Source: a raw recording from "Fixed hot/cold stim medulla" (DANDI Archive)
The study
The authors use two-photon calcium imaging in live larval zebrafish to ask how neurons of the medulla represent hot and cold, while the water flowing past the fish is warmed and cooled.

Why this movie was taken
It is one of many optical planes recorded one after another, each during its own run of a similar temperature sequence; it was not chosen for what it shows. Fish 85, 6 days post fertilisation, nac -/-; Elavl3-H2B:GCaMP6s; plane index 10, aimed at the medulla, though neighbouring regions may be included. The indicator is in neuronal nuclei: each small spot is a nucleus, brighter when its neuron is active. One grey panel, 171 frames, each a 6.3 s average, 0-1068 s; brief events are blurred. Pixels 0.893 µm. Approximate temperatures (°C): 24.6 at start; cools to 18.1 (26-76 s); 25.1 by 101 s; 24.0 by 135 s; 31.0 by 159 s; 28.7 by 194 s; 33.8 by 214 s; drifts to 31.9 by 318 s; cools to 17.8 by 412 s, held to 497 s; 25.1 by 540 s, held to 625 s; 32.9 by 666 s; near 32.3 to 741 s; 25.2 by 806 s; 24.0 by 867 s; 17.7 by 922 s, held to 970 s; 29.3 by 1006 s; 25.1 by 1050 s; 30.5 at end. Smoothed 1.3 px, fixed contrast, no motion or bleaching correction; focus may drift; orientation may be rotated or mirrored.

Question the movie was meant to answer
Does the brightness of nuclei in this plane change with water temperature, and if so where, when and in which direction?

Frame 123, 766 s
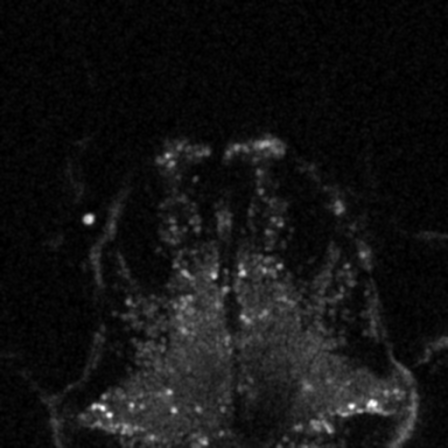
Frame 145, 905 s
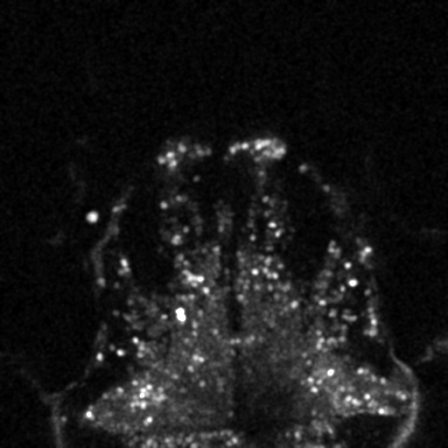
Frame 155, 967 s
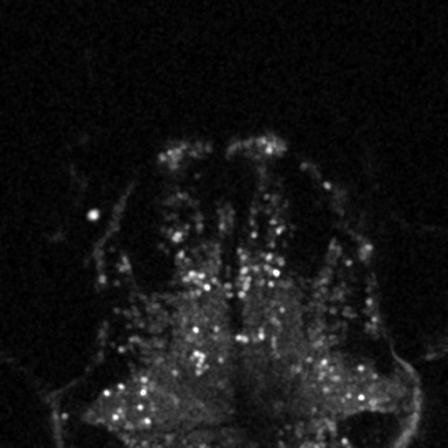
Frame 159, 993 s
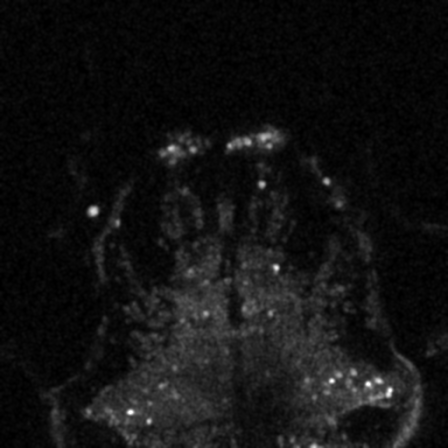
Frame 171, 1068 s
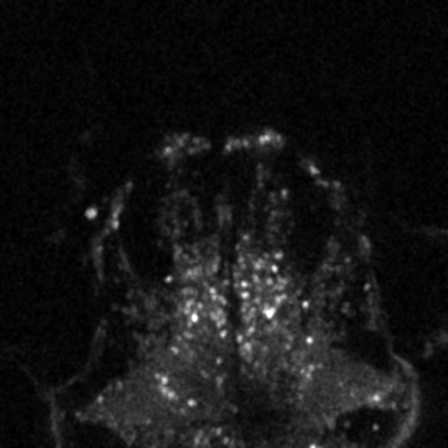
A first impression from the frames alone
Warm-evoked medial bursts may depend on temperature reached, not only on warming rate. The summary set a burst threshold near 0.25 °C/s, but the listed temperatures weaken it. The 625-666 s warming averages about 0.19 °C/s and gives a strong burst at 641-647 s, whereas the 497-540 s rewarming averages about 0.17 °C/s and gives none. The rates are nearly equal, but the second stops at 25 °C. Bursts at 151, 207, 641-647, 999 and 1068 s come at about 27-33 °C by interpolation. Only the 107 s burst occurs near 25 °C, just after a rapid rewarming from cold. Inference: the burst depends on both rate and temperature, with a rate-triggered route after cold and a warm-crossing route from neutral.

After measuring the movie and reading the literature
Warming bursts depend on temperature, not rate alone
In three young zebrafish, a group of hindbrain neurons flashed together within 24 seconds in 18 of 18 warmings that began at about 24-29 °C, but in 0 of 18 that began in the cold, even when the water warmed equally fast.

Neurons beside the midline of the larval hindbrain flash together for a frame or two while the water warms. Does this depend on temperature as well as on speed of warming?

First, what failed. The reader's two 'nearly equal' rates are not equal: the burst at 641-647 s falls in a segment of 0.246 °C/s, against 0.17 °C/s for the silent ramp. That pair cannot separate rate from temperature. Neither the full-rate log nor a tail record was available.

The flashes themselves are real. The same sparse nuclei return in eight frames of the main movie (pattern correlation 0.50-0.80; shuffled 99.9th percentile 0.18), seven of them at 27-33 °C.

Better-matched ramps support the reader's main point. The 76-101 s and 135-159 s ramps have nearly the same rate and length, but the first runs from 18 to 25 °C and the second from 24 to 31 °C. Over all six movies, from three fish and with templates from outside the ramp tested, ramps starting at 24-29 °C produced a burst within 24 s in 18 of 18 cases, and ramps starting at 18-20 °C in 0 of 18. Fish 73 shows the split at half the proposed threshold rate. Rate alone is therefore insufficient. In fish 85 warmth alone is also weak: 5 of 110 steady warm frames, against 22 of 69 warming ones. Fish 73, by contrast, bursts often on warm plateaus.

Whether the temperature reached or a lingering effect of cold matters is open. The long ramp from cold bursts only at 999-1011 s, above 26 °C, in four of four planes of fish 85, but not in fish 90.

The proposed separate route after cold is weak: two of six movies, both after the ramp had ended. Exceptions exist, including plane 1 at 50-56 s while cooling and plane 13 at 955 s in the cold.

The flashes are probably movement. The brain shifts more in burst frames (p=0.0034), though not significantly in two planes alone. Medial medullary reticulospinal cells are active in swimming (PMC10545542). This remains an inference.

Frame averaging blurs timing by up to 6.3 s but could not create the split. A delay of 18 s would abolish the frame-level contrast, though not the within-ramp match in rate and duration. Templates from warm frames may miss other cells, and the template-free check is weaker and reverses slightly in plane 13.

The nearest opened paper, PMC8456632, shows bout statistics set by steady temperature; the equal-rate neural contrast is what is left. No source paper was found. Matched ramps with tail video would settle it.

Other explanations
1. Rate threshold near 0.25 °C/s alone (about 4%). For: every main-movie ramp with a burst averages at least 0.246 °C/s. Against: equal-rate ramps from cold 0/5 in fish 85 and 90 (76 s ramp, within the ramp) versus 5/5 for the 135 s ramp; fish 73 bursts at 0.10-0.16 °C/s.

2. After-effect of cold (starting state or history) rather than temperature reached (about 30%, overlapping with the best explanation). For: start temperature predicts the outcome 18/18 against 0/18. It cannot be told from temperature reached, because no ramp starts cold and is already warm within 24 s; the 970 s ramp finally bursts at 999-1011 s in 4/4 fish 85 planes, above 26 °C, which fits either.

3. Latency after onset or sensor delay (about 7%). For: the frame-level contrast fades with an 18 s delay. Against: the paired ramps are matched for duration, and the 43 s ramp at 497 s gives none in 4/4 fish 85 planes.

4. One adapting filter, temperature above its recent average (about 10%). For: an 80 s filter fits as well as filter plus temperature (-118.6 each). Against: ramps from cold rise 7 °C with no in-ramp burst where ramps from 25 °C need about 4 °C.

5. Two separate routes, the reader's version (about 5%). For: main 106 s, plane 1 113 s. Against: 2 of 6 movies, both after the ramp ended; may be lagged or spontaneous movement.

6. Optical or averaging artefact (under 3%). Movement could shift focus, but the same sparse nuclei return after registration and in low-displacement frames. The 6.3 s averaging blurs onset by up to one frame and may merge bursts; it cannot create an 18/18 against 0/18 split. One plane is sampled at a time, so bursts of other cells can be missed.

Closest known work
Nearest opened: PMC8456632 (Le Goc 2021). Steady bath temperature sets bout statistics; mean interbout interval falls from 1.4 to 1 s from 18 to 26 °C, then bout frequency is essentially unchanged. Same: movement depends on absolute temperature. Differs: behaviour only, no ramps, no imaging. It cites Haesemeyer 2015 (Cell Systems) and 2018 (Neuron) for responses to temperature change and the circuit; neither was retrievable, so any closer match there is a lead from memory. What is left as new: an equal-rate contrast in a medial hindbrain ensemble between warming from cold and from neutral.

PMC10545542 (opened): medial medullary V2a reticulospinal neurons active in forward swimming. Same: medial medulla, movement. Differs: no temperature.

PMC5025543 (opened): 5 min heat or cold changes dark avoidance and lowers velocity; no ramps or neural data.

PMC12119039 (not opened; abstract): reticulospinal transgenic lines; anatomy.

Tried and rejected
Population-jump counts alone mix cold-responsive cells with the ensemble, so I used templates. Templates come from warm frames, so bursts recruiting other cells (plane 1 at 578 s) are under-counted. The template-free check separates 503-545 s from 630-665 s only moderately: main 2.1 against 5.7%, plane 1 5.2 against 7.7%, plane 13 2.4 against 2.1% (reversed), plane 17 0.3 against 2.3%, fish 90 0.9 against 4.7%, fish 73 2.0 against 7.0%. It also shows large jumps around the first rewarming in main (9.3%) and plane 1 (22.7%, at 113 s). Fish 73 template frames were provisional. The near-equal rates in plane 1 (0.160 against 0.176 °C/s) were not used, because the coarse fit may hide faster segments. A guessed paper id was unrelated.

